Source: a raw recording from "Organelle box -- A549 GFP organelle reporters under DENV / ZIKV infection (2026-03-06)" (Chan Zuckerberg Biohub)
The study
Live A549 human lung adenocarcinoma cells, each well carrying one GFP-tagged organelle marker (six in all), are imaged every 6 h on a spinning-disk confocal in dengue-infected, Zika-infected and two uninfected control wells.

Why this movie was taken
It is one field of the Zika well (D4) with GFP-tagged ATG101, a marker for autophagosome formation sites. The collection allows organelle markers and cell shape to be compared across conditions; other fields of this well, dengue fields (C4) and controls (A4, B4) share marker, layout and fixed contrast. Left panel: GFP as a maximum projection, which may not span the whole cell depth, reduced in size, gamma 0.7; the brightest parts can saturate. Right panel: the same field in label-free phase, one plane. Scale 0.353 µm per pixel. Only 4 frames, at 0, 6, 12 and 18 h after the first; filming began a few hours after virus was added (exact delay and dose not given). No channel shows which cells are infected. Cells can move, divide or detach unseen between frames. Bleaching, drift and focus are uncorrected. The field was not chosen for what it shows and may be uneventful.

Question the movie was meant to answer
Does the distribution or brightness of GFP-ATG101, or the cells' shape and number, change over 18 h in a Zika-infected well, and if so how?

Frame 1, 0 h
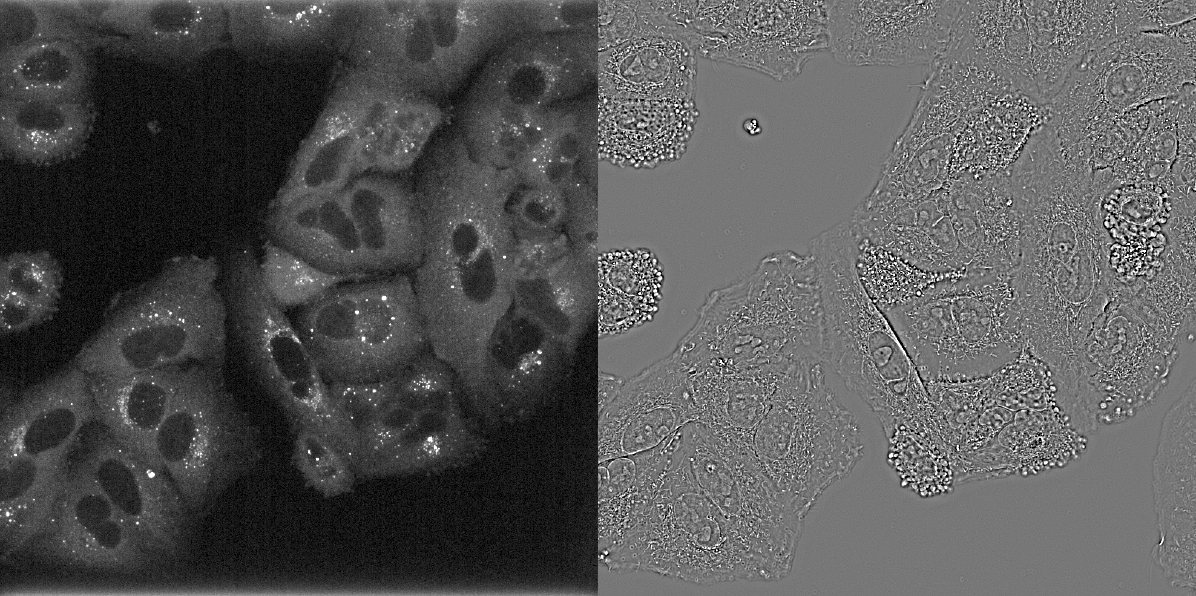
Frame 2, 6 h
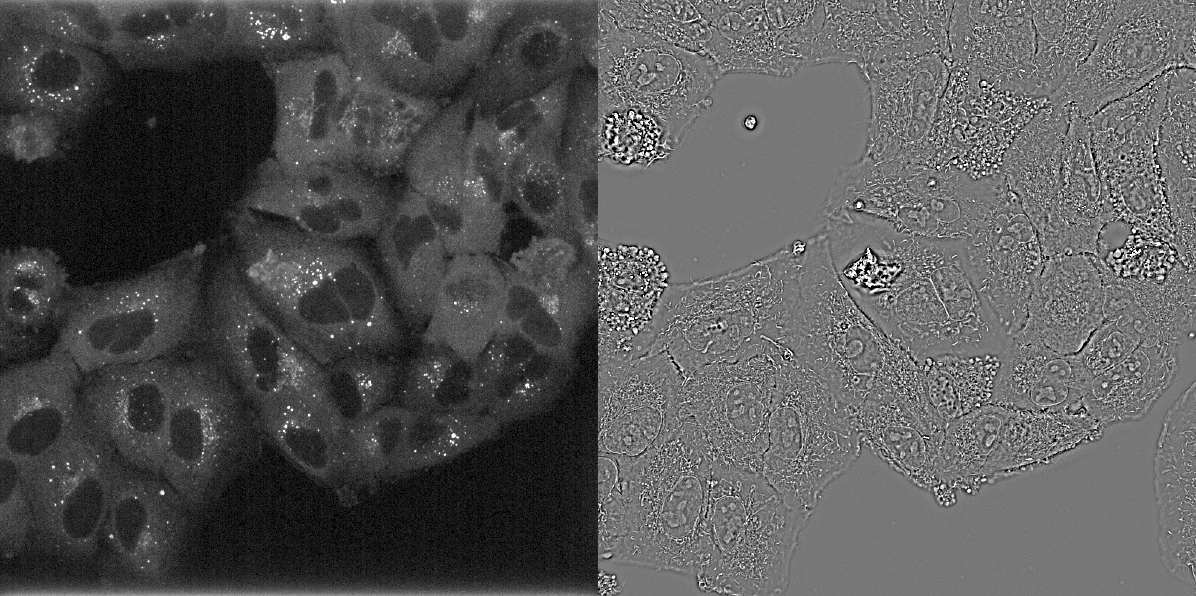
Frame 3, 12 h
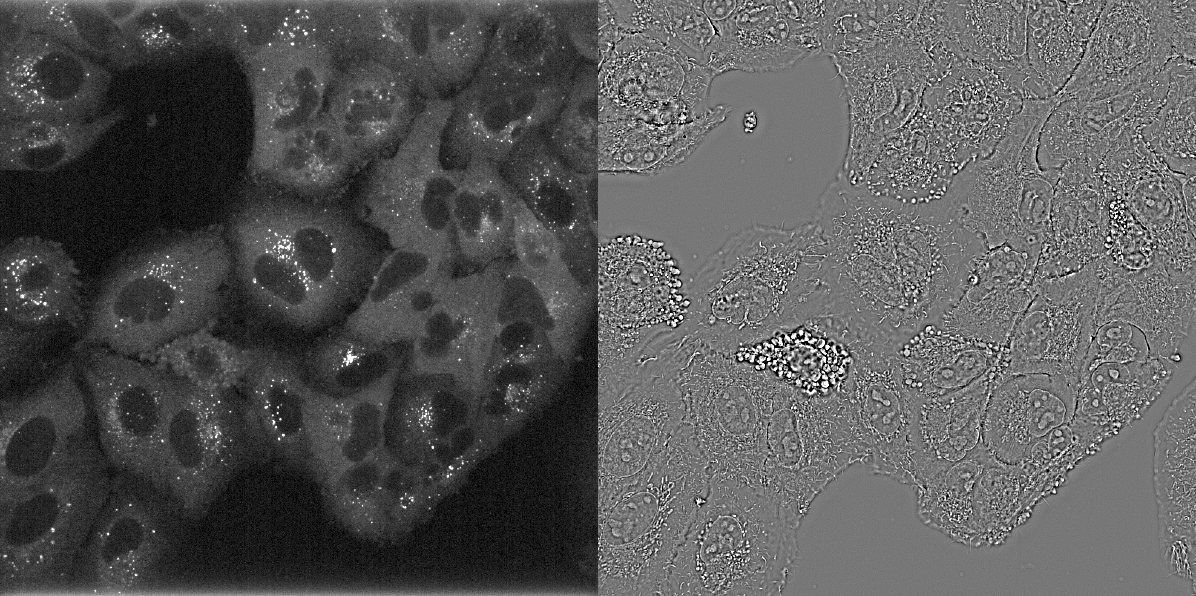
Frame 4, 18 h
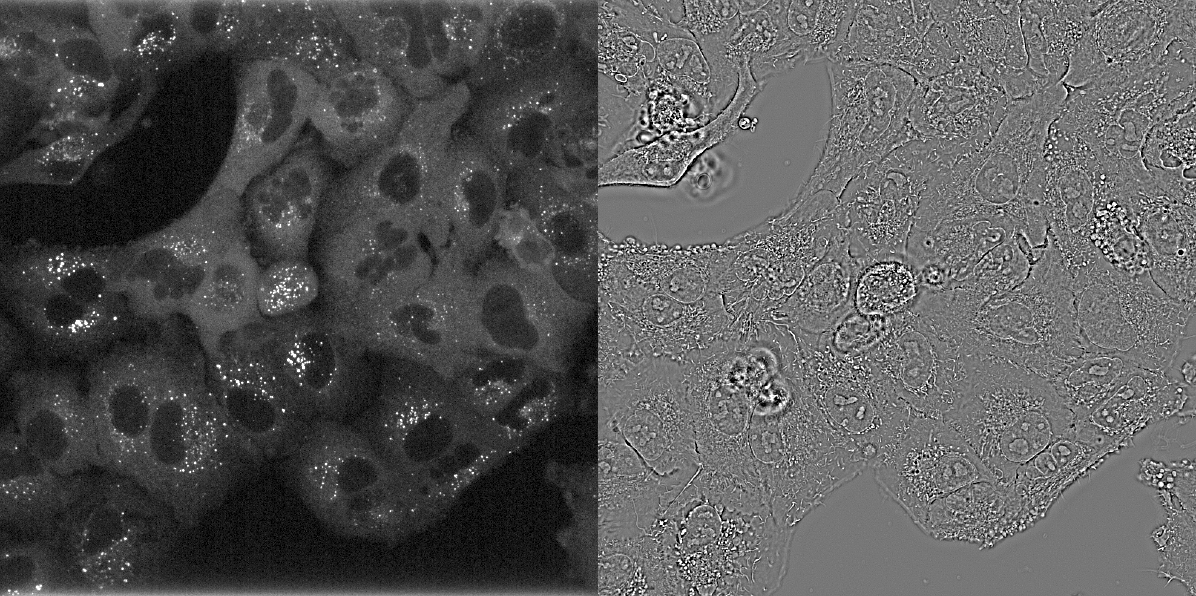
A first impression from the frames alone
Delayed rise in ATG101 puncta while the bulk of the protein stays cytosolic. Seen: puncta per cell area are flat from 0 to 6 h, then rise at 12 h and again at 18 h. By the earlier measurements they rise about 1.4-fold over 18 h by a fixed threshold. Cells that never round up take part; around the paired nuclei of the left island the count goes from about 20 to 56. Known: the ULK1 complex gathers at initiation sites when autophagy is induced. Inference: a delayed rise fits a response developing over hours, such as virus replication, crowding or medium depletion. Slower turnover, stable aggregates and autofluorescent lysosomes fit equally well. The rise is larger than in the uninfected fields examined, but the Zika fields come from one well.

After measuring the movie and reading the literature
Autophagy-start spots brighten late in a Zika-infected well
In 3 of 3 fields examined from one Zika-infected well, but in none of 3 dengue or uninfected fields, bright spots of an autophagy-starting protein became about 1.3 to 1.6 times denser over 18 hours while most of the protein stayed diffuse; whether the virus is the cause was not tested.

What cannot be tested comes first: nothing marks infected cells, there is one Zika well, and no flux or second autophagy marker. Cause and mechanism are inference.

GFP-ATG101 reports the ULK1 complex, which gathers where autophagosomes form (established). In this field its dots become denser by 18 h: 1.38-fold raw (1.13-1.71), the brightest 1.78-fold. They hold about 7% of the GFP at 0 h and 9% at 18 h, so the pool stays cytosolic, and mean GFP falls. In the flat paired-nuclei cell, fine clusters become separate bright dots, 36 to 72 at a moderate threshold, in an outline that grew by about 40%.

Could the imaging have made it? Partly. Spots sharpen in all six movies, which inflates counts. With every frame brought to one sharpness the rise here is 1.31-fold (1.05-1.66), and the 12 h step shrinks to 1.04. The same test gives 1.33 and 1.56 in the other Zika fields, 0.87 and 1.12 in uninfected fields and 1.02 in dengue: intervals exclude 1 in 3 of 3 Zika and 0 of 3 other fields. The rise survives other cell masks and removal of the spot-rich rounded cell. The maximum projection may not span the whole cell, so flattening cells could bring more dots into range; this was not testable, though un1_7 spread most in area without a rise.

Evidence against a strong reading: one uninfected field rose 1.32-fold raw. Under heavy blur the clustered area here is flat, and that uninfected field exceeds ZIKV_3 at two thresholds. So the change is consolidation into small bright dots more than growth of all clustered signal. Delay is seen in 2 of 3 Zika fields. Spot brightness hardly follows cytosolic GFP, and spots have a weak phase excess, similar in all conditions and smaller than if 10% sat on bright granules.

I judge the difference between these fields real (about 80%), Zika as its cause under even (45%), and increased initiation, rather than slower turnover or condensates, about 30%.

The record has no paper. The nearest result I opened is Zika-induced AMPK-mTOR-ULK1 signalling with LC3-II in hepatoma cells at 24 h; LC3-II also rises by 18 h in endothelial cells, and flavivirus exit uses Ulk1. What is left as new is a live ATG101 time course in A549, an upstream marker for an expected response. Per-cell counts against viral antigen in replicate wells, with FIP200, p62, LC3 and bafilomycin, would decide it.

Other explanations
1. Focus or sharpness drift. Real in all 6 movies and inflates raw counts; matching lowers un2_8 from 1.32 to 1.12 but leaves 3 of 3 Zika fields. Sole cause: about 10%. 
2. Well-to-well difference unrelated to virus (medium, temperature, position). Cannot be excluded with one Zika well: about 35%. Crowding alone is unlikely: un1_7 filled most (area 22.0 to 31.9) with no rise. 
3. Slower turnover, stalled sites or condensates, e.g. p62 bodies that recruit FIP200 (PMC12187132). Fits the brightest spots rising most; not separable from induction at 6 h spacing. About 35%, and may itself be virus-driven. 
4. Autofluorescent lysosomes or granules. Spot amplitude hardly follows local cytosolic GFP (rho -0.07 to 0.16), which gives no support for recruitment. A small phase excess at spots exists: positive in 22 of 24 frames, combined z 4.4. A simulated 10% of spots on bright granules gives median z 3.3 per frame and 25% gives 6.4, against a typical 1 here, so few spots sit on phase-bright granules; it is similar in all conditions. Phase-dark lysosomes remain possible. About 10%. 
5. Brighter reporter: mean GFP falls or stays flat in 6 of 6 movies. Rejected. 
6. Rounding or dying cells: rise stays 1.27-fold without the spot-rich rounded cell. Not the main source.

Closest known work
NEAREST: PMC9667116 (opened, passages read): Zika in Huh7 at 24 h; AMPK active, ULK1 Ser556 phosphorylation up, mTOR activity and ULK1 Ser757 phosphorylation down, LC3-II up. Same: Zika engages the ULK1 step. Differs: blots at one time in hepatoma cells; no ULK1-complex puncta in passages read. What is left as new: live ATG101 dot counts over time in A549, with dengue and uninfected fields alongside. 
PMC5977252 (opened, passages): HUVEC; LC3-II up by 18 hpi, p62 falls from 12 h, LC3 dots at 24 h. Same direction and timing; later marker, other cell type. 
PMC13288479 (opened, passages): Zika in A549; replication vesicles cluster asymmetrically beside the nucleus in about 80% of infected cells by 24 hpi, aggresome-like. Same cells; no ATG101 in passages read, and here dots spread rather than gather. 
PMC7564011 (opened, passages): dengue and Zika exit in autophagosome-derived carriers depends on Ulk1; no ATG101 puncta in passages read. 
PMC12187132 (opened, passages): ULK complex structure; p62 bodies may recruit FIP200. 
PMC7642411 (abstract only): coxsackievirus bypasses the ULK complex, so engagement is not automatic.

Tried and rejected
Raw counts as sole evidence: rejected, since all movies sharpen and un2_8 rises 1.32-fold raw; replaced by common sharpness. A 12 h step in the main movie: 1.14 raw (interval includes 1), 1.04 matched; dropped. Heavy blur: thresholded area flat, and counts overlap between ZIKV_3 and un2_8; limits the claim to small bright dots. Dips as a noise control rise with spots (surround effect); not used. First phase test was read as no signature; pooled over 24 frames it is weak but positive, so that statement is withdrawn. Tile burden against cytosolic GFP: weakly positive in most movies, not condition-specific. Tile distribution: 90th percentile 3.07 to 4.50 in main, 2.40 to 2.69 in un2_8; fits a responding subset, but tiles are not cells. Not done: per-cell segmentation. Four listed movies not opened (limit of five).

